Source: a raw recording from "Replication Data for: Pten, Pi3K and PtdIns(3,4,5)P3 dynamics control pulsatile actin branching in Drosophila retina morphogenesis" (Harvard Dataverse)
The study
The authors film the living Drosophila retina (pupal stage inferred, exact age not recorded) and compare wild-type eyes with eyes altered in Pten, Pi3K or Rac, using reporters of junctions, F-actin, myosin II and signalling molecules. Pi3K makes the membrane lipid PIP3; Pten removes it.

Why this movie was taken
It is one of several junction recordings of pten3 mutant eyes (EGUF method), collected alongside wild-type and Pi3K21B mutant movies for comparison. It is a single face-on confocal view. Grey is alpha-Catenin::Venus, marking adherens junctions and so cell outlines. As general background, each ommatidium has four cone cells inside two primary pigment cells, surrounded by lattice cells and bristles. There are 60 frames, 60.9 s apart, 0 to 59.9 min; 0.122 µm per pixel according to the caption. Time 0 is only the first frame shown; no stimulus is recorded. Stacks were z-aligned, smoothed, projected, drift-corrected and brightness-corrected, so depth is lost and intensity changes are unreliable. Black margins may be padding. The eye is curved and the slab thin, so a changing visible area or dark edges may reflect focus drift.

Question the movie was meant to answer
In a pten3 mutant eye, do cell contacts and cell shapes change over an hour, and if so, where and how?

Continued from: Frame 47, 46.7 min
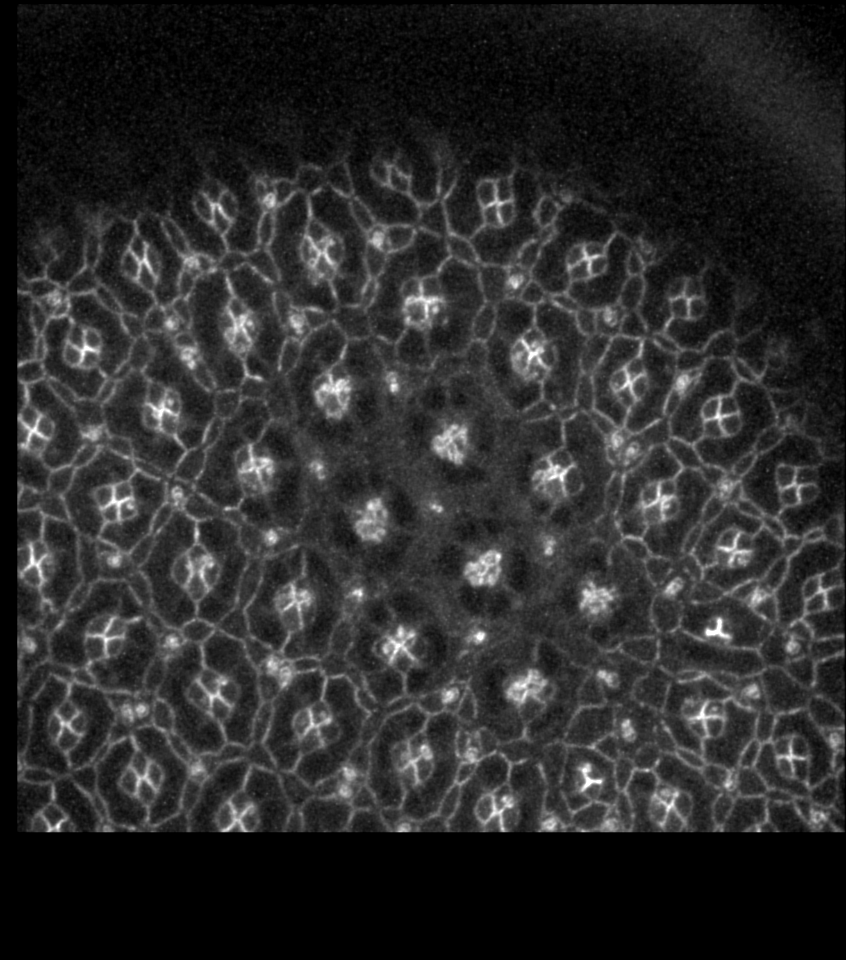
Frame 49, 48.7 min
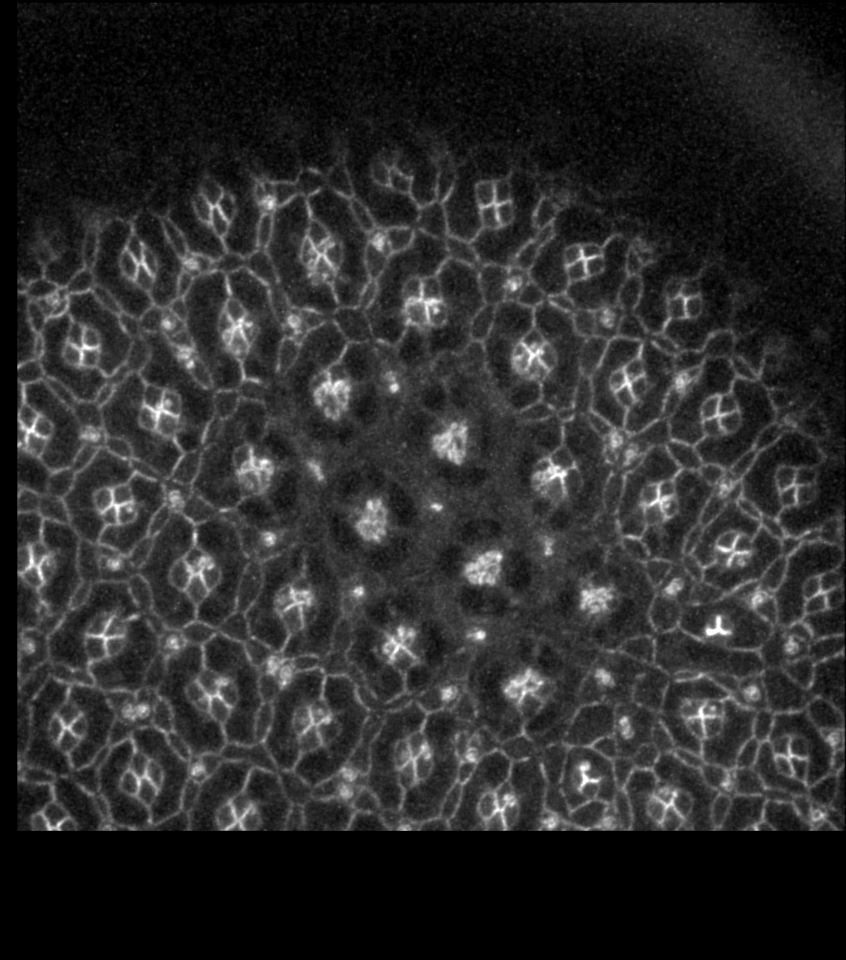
The remodelled lattice contacts hold over these two minutes. Beside the lower three-armed core, the two lattice cells that filled the gap stay joined through a narrow waist. Above the bristle group, the lengthening lattice cell reaches, or nearly reaches, the corner once occupied by the slender cell, so its edges are still extending. Other slender and broad lattice cells left of the centre keep their contacts and only bend slightly. Two minutes could catch only part of a slow contraction–expansion cycle, so the quiet edges need not be inactive.

The central cells remain sampled below their adherens belt, with the same rosettes ringed by dark profiles. One quartet at the upper rim dims while most other rim quartets stay clear, so any depth change is small and uneven.

Both abnormal cores remain three-armed and keep nearly the same arm angles. The lower one's more even Y therefore persists through this interval, though its cause is still unclear.

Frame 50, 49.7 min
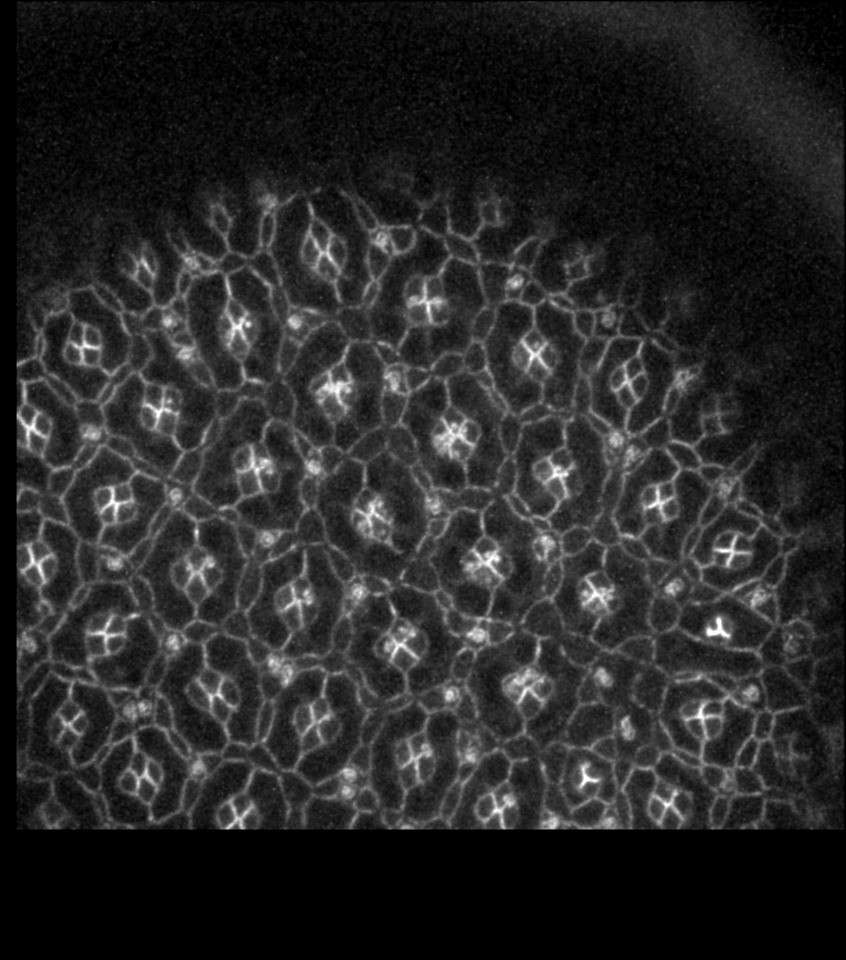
The central lattice cells and primary cells are still joined in an intact sheet, and the slab has returned to their adherens belt. Within a minute, alpha-Catenin outlines reappear around all the central ommatidia, while the quartets along the upper and right rim dim or vanish. Opposite changes at the centre and rim again point to a depth shift on a domed eye, not to junctions rebuilding in one place and dissolving in another.

The remodelled contacts survive this shift. The lattice cells beside the lower three-armed core stay joined through their narrow waist, and the cell above the bristle group now spans the former gap with continuous edges. Their new arrangement is therefore unlikely to come from the sampled level alone.

The isolated central spots now sit among lattice-cell junctions at the corners between ommatidia, which supports reading them as bristle groups. Cone contacts reappear over several rosettes, with lobed signal still beside or beneath them, as expected if photoreceptor junctions lie just below.

Between the clear ommatidia to the right of the centre, lattice cells keep their neighbours and no edge visibly collapses or expands. Both abnormal cores remain three-armed. This minute cannot reveal central edge dynamics, because those edges were unsampled at its start.

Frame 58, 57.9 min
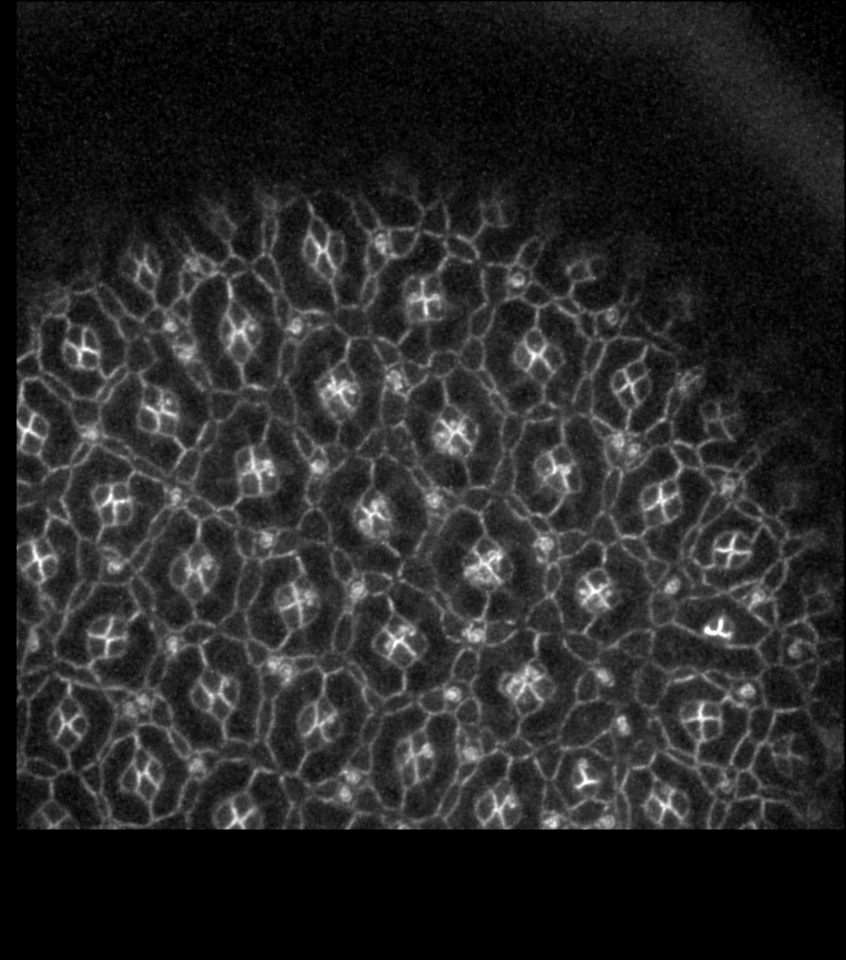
Lattice cells keep changing shape while the central network holds its connections. Toward the left rim, one lattice cell grows from about 10 to 12 µm² and becomes a broad polygon, roughly two and a half times its area before 35 min, while keeping clear edges. Beside the lower three-armed core, the opposite happens: the gap's flanking edges draw in from about 2.2 to 1.5 µm apart, and the lattice cells above and below taper to meet near a point by 55–57 min. That place has thus narrowed, collapsed, widened and begun to narrow again, the closest this movie comes to a contraction–expansion cycle. Changing edge tension is the likely driver, but no force reporter is present.

In the centre, the adherens belt stays sampled almost continuously. Primary cells keep their primary–primary contacts, bristle groups keep their lattice neighbours, and I see no central edge collapse. A small lattice cell beside an upper bristle group becomes somewhat more angular, perhaps through a local change in tension, though slight depth change could also alter it. Some central edges later become fainter, probably another gentle depth drift.

The mixed lattice does not become more regular, and both abnormal cores remain three-armed despite slight changes in arm angle. Without a stage-matched wild-type eye, these dynamics cannot be attributed to Pten loss.

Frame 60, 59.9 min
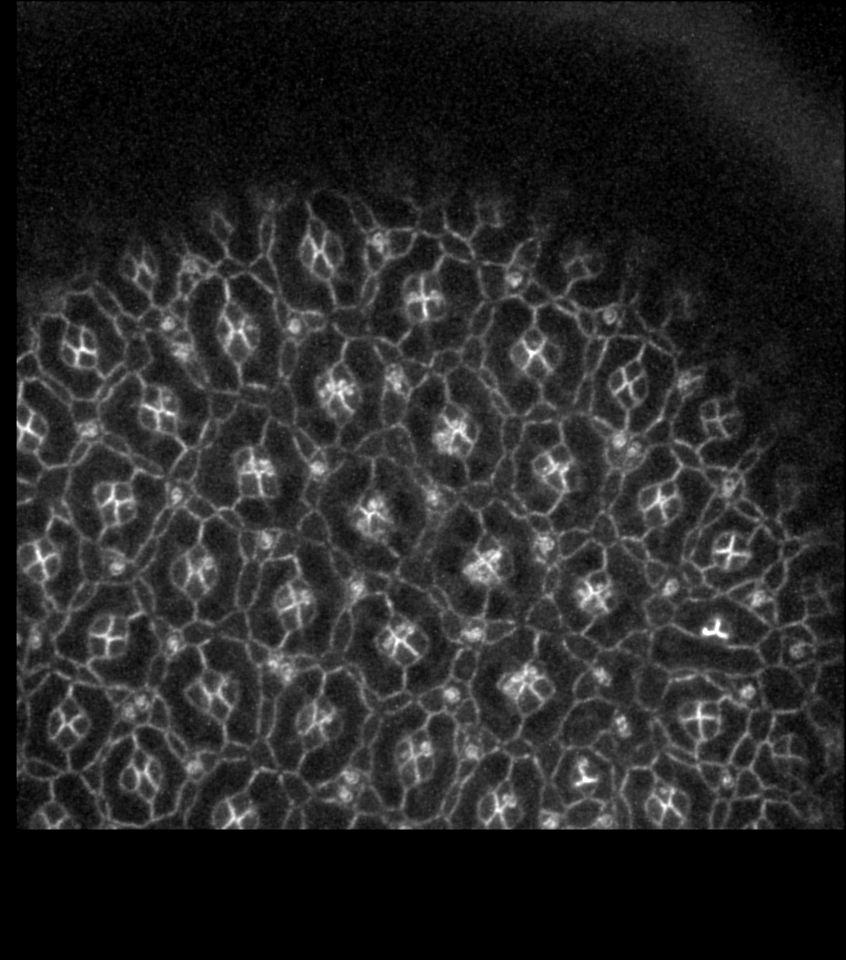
The retinal epithelium ends the hour with most of its arrangement intact, and these last two minutes add no clear remodelling. The lattice cells beside the lower three-armed core still meet near a point, the enlarged lattice cell toward the left rim stays broad, and the small cell beside the upper bristle group keeps its form. Central lattice borders grow slightly fainter while a quartet at the right rim sharpens a little, so the slab is probably beginning to sink below the central adherens belt again. Both abnormal cores keep three arms at nearly unchanged angles.

Over the hour, cone contacts and most central lattice contacts are stable, but the lattice is not static. In three well-focused places a small or slender lattice cell shrinks until its outline is lost and a neighbour spreads into the gap over roughly 10–30 minutes. Elsewhere, individual lattice cells more than double their apical area. These are slow, scattered changes: most lattice cells do not exchange neighbours, and the pattern does not become more regular. Shrinking cells may contract and re-expand below resolution, or leave the epithelium; junctions alone cannot tell. Any effect of Pten loss needs a stage-matched wild-type comparison.

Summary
The pupal retina is a junction-coupled epithelium: cone quartets sit inside primary pigment cells, and lattice cells and bristle groups link neighbouring ommatidia. Adherens junctions transmit actomyosin tension, so contact lengths reflect contraction balanced against adhesion and protrusion; forces were not measured here. At 0 min the mutant eye was already patterned, with an uneven lattice and two three-armed cone cores. Over the hour, cone contacts and most lattice contacts persisted, but some lattice cells remodelled slowly. In three places a small or slender cell shrank until its outline was lost, and neighbours spread into the gap. Elsewhere, single lattice cells more than doubled their apical area.

The largest changes in view were in sampled depth. Central outlines faded and then returned within about a minute, at 3, 6, 19, 30.5 and 49.7 min, in largely the same arrangement. Each return cost part of the rim, which never fully recovered, suggesting net drift or tilt as well. Central junctions were therefore most likely lost from view, not dismantled. The local changes persisted across these shifts, so depth does not explain them.

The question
Yes: contacts and shapes change, mainly in scattered lattice cells. Toward the left rim, a cell beside a bristle group shrank from 3 min and was unresolved from about 11 min; its neighbour took its place by 22 min and grew. Above another bristle group, a slender cell fell from about 4 to under 2 µm² by 20 min, then vanished, and the cell below spanned the gap by 49.7 min. Beside the lower three-armed core, a thin cell's edges converged from about 18 min and left a gap by 28 min; from 38.6 min the cells above and below opened into it and met by 45–47 min, then narrowed again. One lattice cell grew from about 5 to 12 µm² between 35 and 58 min. Cone crosses kept their contacts, with small changes in arm angle. The best central windows, 30.5–35 and 49.7–57.9 min, showed no clear neighbour exchange. Faster pulsing of single edges is unresolved. A wild-type movie from this set has a more crowded, apparently younger lattice, so it cannot show what Pten loss changes.

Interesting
1. Both three-armed cores lie in the same part of the eye, near broad lattice cells, and one collapsing lattice cell borders the lower core. Cone-cell loss and lattice irregularity may share a local patterning fault. The three arms are clear; the link is a guess from few cases. Cone and lattice fate markers, with counts across many mutant and wild-type eyes, would test it.

2. Slender lattice cells lose their outlines and neighbours fill in. They may contract reversibly, or be eliminated: reduced apical area predicts death of such cells in wild-type retinas (PMC2895643). The shrinkage is clear; the cell's fate is not. Full-depth stacks with membrane, myosin II and caspase reporters would separate the two.

3. The centre fades slowly and returns abruptly, at irregular intervals. The eye may settle and then jerk with pupal movement, or stage drift or z-alignment may step. The pattern is clear; its cause is not. Unaligned stacks with beads on the coverslip would separate tissue motion from processing.

